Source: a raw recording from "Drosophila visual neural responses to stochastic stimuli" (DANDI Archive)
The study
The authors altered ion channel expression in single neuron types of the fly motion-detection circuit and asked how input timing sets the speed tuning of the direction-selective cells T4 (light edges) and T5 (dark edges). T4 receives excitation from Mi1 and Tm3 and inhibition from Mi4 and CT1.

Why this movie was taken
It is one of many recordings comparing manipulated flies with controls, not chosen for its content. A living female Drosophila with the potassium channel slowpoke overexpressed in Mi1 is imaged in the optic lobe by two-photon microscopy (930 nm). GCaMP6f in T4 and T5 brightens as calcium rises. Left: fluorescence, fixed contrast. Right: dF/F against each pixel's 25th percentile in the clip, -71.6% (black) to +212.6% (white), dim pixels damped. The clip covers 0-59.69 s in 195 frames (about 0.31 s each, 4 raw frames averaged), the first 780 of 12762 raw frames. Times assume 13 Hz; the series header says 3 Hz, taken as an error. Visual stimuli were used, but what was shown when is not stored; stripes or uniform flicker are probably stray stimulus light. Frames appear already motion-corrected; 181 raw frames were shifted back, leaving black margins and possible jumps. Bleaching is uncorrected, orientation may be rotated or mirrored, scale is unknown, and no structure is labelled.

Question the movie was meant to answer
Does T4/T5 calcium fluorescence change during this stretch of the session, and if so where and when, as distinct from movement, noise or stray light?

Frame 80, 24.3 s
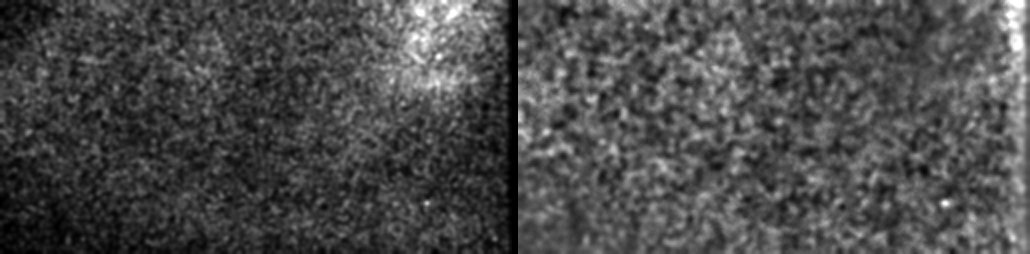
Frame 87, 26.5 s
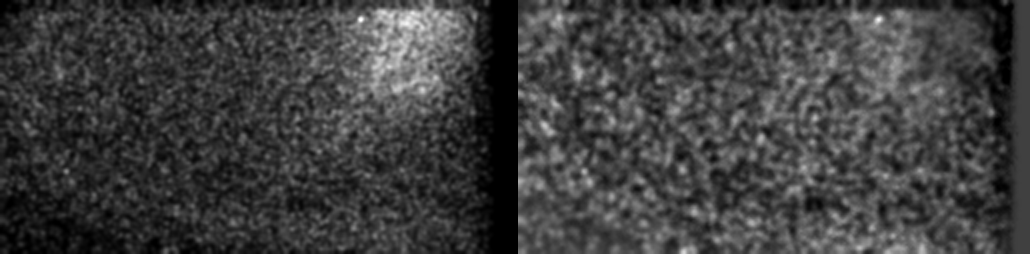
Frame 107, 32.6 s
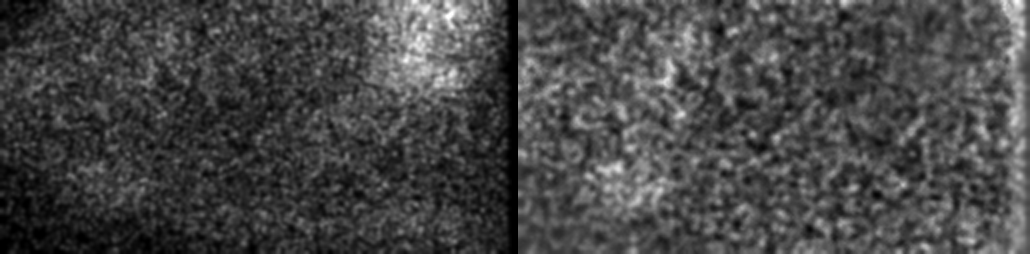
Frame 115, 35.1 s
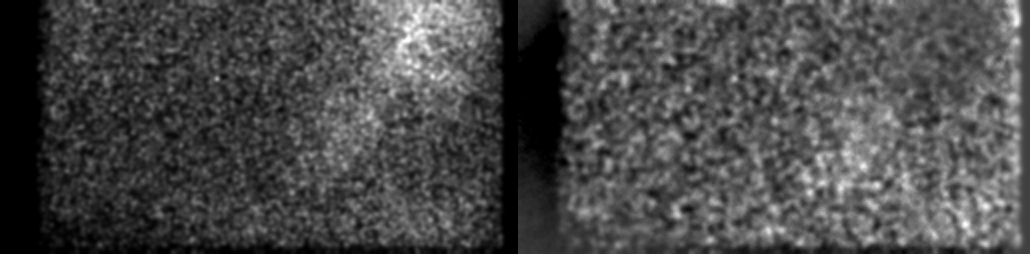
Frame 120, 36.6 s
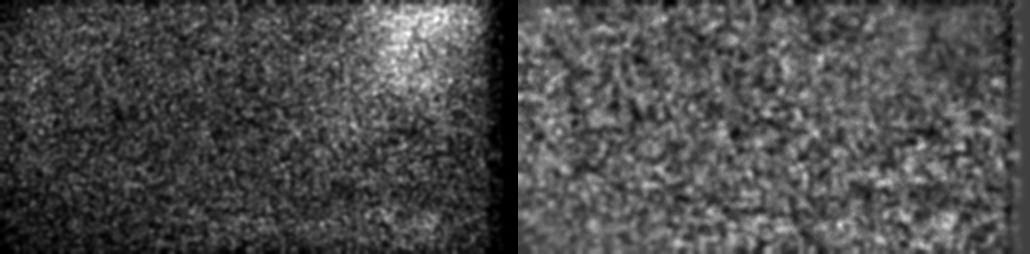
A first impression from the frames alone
Outer neuropil responds in the two completed rising-light waves but is nearly silent at matching phases of the two falling-light waves. Seen: two strong groups glow in the outer neuropil at 12.3-12.9 s and an oblique chain at 14.5 s. About 12 s later (24.3-26.5 s) only a fading cloud remains and no chain appears. In the inward pair, two outer groups are clear at 32.6 s, but at 44.3 s, about 12 s later, the same tissue is quiet; the next wave is first noted at 46.2-46.5 s, partly near the far edge but almost together with the middle. The deficit thus recurs for both travel directions, so it is not simply a direction effect. Inference: stray light suggests rising = bright edge (T4) and falling = dark edge (T5), so the outer processes may be mainly T4 and the tissue nearer the patch mixed. From other work, T4 dendrites lie in the medulla and T5 dendrites in the lobula, while both have axons in the lobula plate, so such a spatial split could mark an anatomical boundary in the plane. Alternatives are lower contrast for dark edges, low signal, or a small focus change.

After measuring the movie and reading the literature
One brain strip answers light edges, not dark
In this fly's visual brain, a strip along one edge of the image lit up in both sweeps that came with brightening and showed no clear response in both that came with darkening, as expected if it holds the input branches of the light-edge motion cells, though that identity was not tested.

Not tested: the strip carries no label, the stimulus log is absent, and the genetic control shows no scorable strip. Compartment identity is therefore inference.

T4 cells report moving light edges and T5 cells dark ones. T4 dendrites lie in medulla layer 10, T5 dendrites in the lobula, and both send axons to the lobula plate. A plane through these places should contain tissue answering only light edges and tissue answering both.

The reader saw outer tissue glow in two rising-light waves and stay quiet in two falling-light ones. The waves are real: sweeps at about 11-15, 22.5-25, 32-36 and 45-47.5 s, two per direction. Other movies show similar timing of light steps. That rising light means a bright edge is inferred.

The silence is real but misplaced. Lower outer tissue answered 2 of 2 rising waves (37, 25) and had no clear response in 2 of 2 falling ones (3, -3; null SD 1.4). Lower tissue nearer the patch matched it (21, 1, 22, -2), while upper-left outer tissue did answer falling light. The ON index follows y (rho 0.65), hardly x (-0.19). So the boundary is a strip along the lower edge, not outer against inner. Tissue with equal ON responses kept clear OFF ones (13.7, 8.8), and none of 121 displaced masks was as ON-only. Against this, the rectangle was drawn after seeing the maps, and an intensity-only mask was less clean (OFF/ON 0.15; 12% of displaced masks as low). OFF responses below about 30% of ON would be missed. Averaging, smoothing and stray-light correction treat both polarities alike and are unlikely causes, but there is only one repeat per condition.

An ON-only band picked by intensity recurs in 2 of 5 other movies: clearly in a second Mi1-slo fly, whose sharply bordered band lights only in the rising waves while terminals also light in the first falling one, and in a CT1-TNT fly, where surrounding tissue is also nearly OFF-silent, which weakens it. A third has a weaker bias; two, including the control, cannot be scored. In the main movie and the Mi1-slo fly the strip answers both sweep directions.

Best explanation, about 75%: T4 dendrites in medulla layer 10, the rest mainly mixed lobula-plate terminals. T4-rich axons, or generally weak dark-edge responses, remain possible. The reader's idea of an anatomical boundary is supported in kind, and its location corrected.

This is known biology. PMC10673857 (opened) imaged T4 and T5 dendrites in their separate neuropils from a shared driver and found the expected preferences. What remains is a crude one-plane map. The source paper could not be opened.

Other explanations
1) Generally weak dark-edge responses or low contrast, about 12% as sole cause. FOR: OFF is weaker outside the strip too (mid tissue OFF/ON 0.56, OFF2 weakest; rest 0.19 in rec_15982949 and 0.20 in rec_15982559). AGAINST: in this movie ON-matched tissue kept OFF 13.7/8.8. In rec_15982559 this rival is not excluded.
2) T4-rich lobula-plate axons rather than dendrites, about 15%. FOR: the main strip has no landmark. AGAINST: band shape in rec_15982949 and response to both directions.
3) Focus or movement, under 5%. The deficit recurs about 23 s apart with a normal ON2 between; patch position drifts a few px; focus not measured.
4) Stray-light subtraction, under 3%. Three corrections agree.
5) Mi1-slo effect: no evidence for it, since a CT1-TNT fly has a similar band; not excluded, because no control band was scored.
Probabilities are judgements and overlap, because rival 1 can add to the main explanation.

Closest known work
NEAREST: PMC10673857 (opened) imaged T4 dendrites in the medulla and T5 dendrites in the lobula from one shared driver, 'where the cells can be unambiguously identified'; T4 ROIs preferred ON and T5 ROIs OFF edges. Same: compartment predicts polarity. Differs: jRGECO1a, other stimuli, small field. Left as new: only a crude one-plane map from single repeats, no new principle.
PMC7069908 (opened): review of Maisak 2013; T4 with little or no OFF response, T5 the reverse.
PMC4496578 (opened): T4 dendrites M10, T5 Lo1, axons of both in the four lobula-plate strata; anatomy.
PMC13211874 (opened): ON and OFF edges used to select T4/T5 terminals.
PMC13096777 (opened): T4c dendrite imaging in the medulla with gratings.
PMC8371135 (opened): T5 dendrites imaged in the lobula.
PMC5582866, PMC5047565 (opened): lobula-plate terminals.
Maisak 2013 itself was not opened.

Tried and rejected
Raw kymographs; ROI traces (one ROI contaminated by the 12.3 s black margin); block maps with null windows; ON index against x and y, which rejected outer/inner; light-offset variants and injection; per-block exceedance; intensity mask, ON-matched tissue, displaced masks and sweep direction.
Measurements against the reading: main intensity mask OFF/ON 0.15, 12% of displaced masks as low; rec_15982949 one strip null window 41% of blocks above threshold, from the long plateau after its wave, displaced-mask fraction 5.4%; rec_15982559 surrounding tissue nearly OFF-silent (3 and 8% of blocks); rec_15982545 strip OFF2 8.6 but one null window 11.6; control corner did not respond at all (ON -0.4/1.5); Tm3-slo corner ON 3.7/16.6 with null SD 2.9, not counted.
Processing: 4-frame averaging (0.31 s), 1 px smoothing and 8-bit display treat both polarities alike and could blunt brief signals, but neighbours keep their OFF waves. The dF/F panel was not used. Peak-in-window favours longer windows: OFF2 used 3.5 s against 4.7-5 s, which slightly lowers OFF2. The 10-s baseline median can trim slow responses. The excerpt holds one falling and one rising wave per direction, so no averaging over repeats was possible.

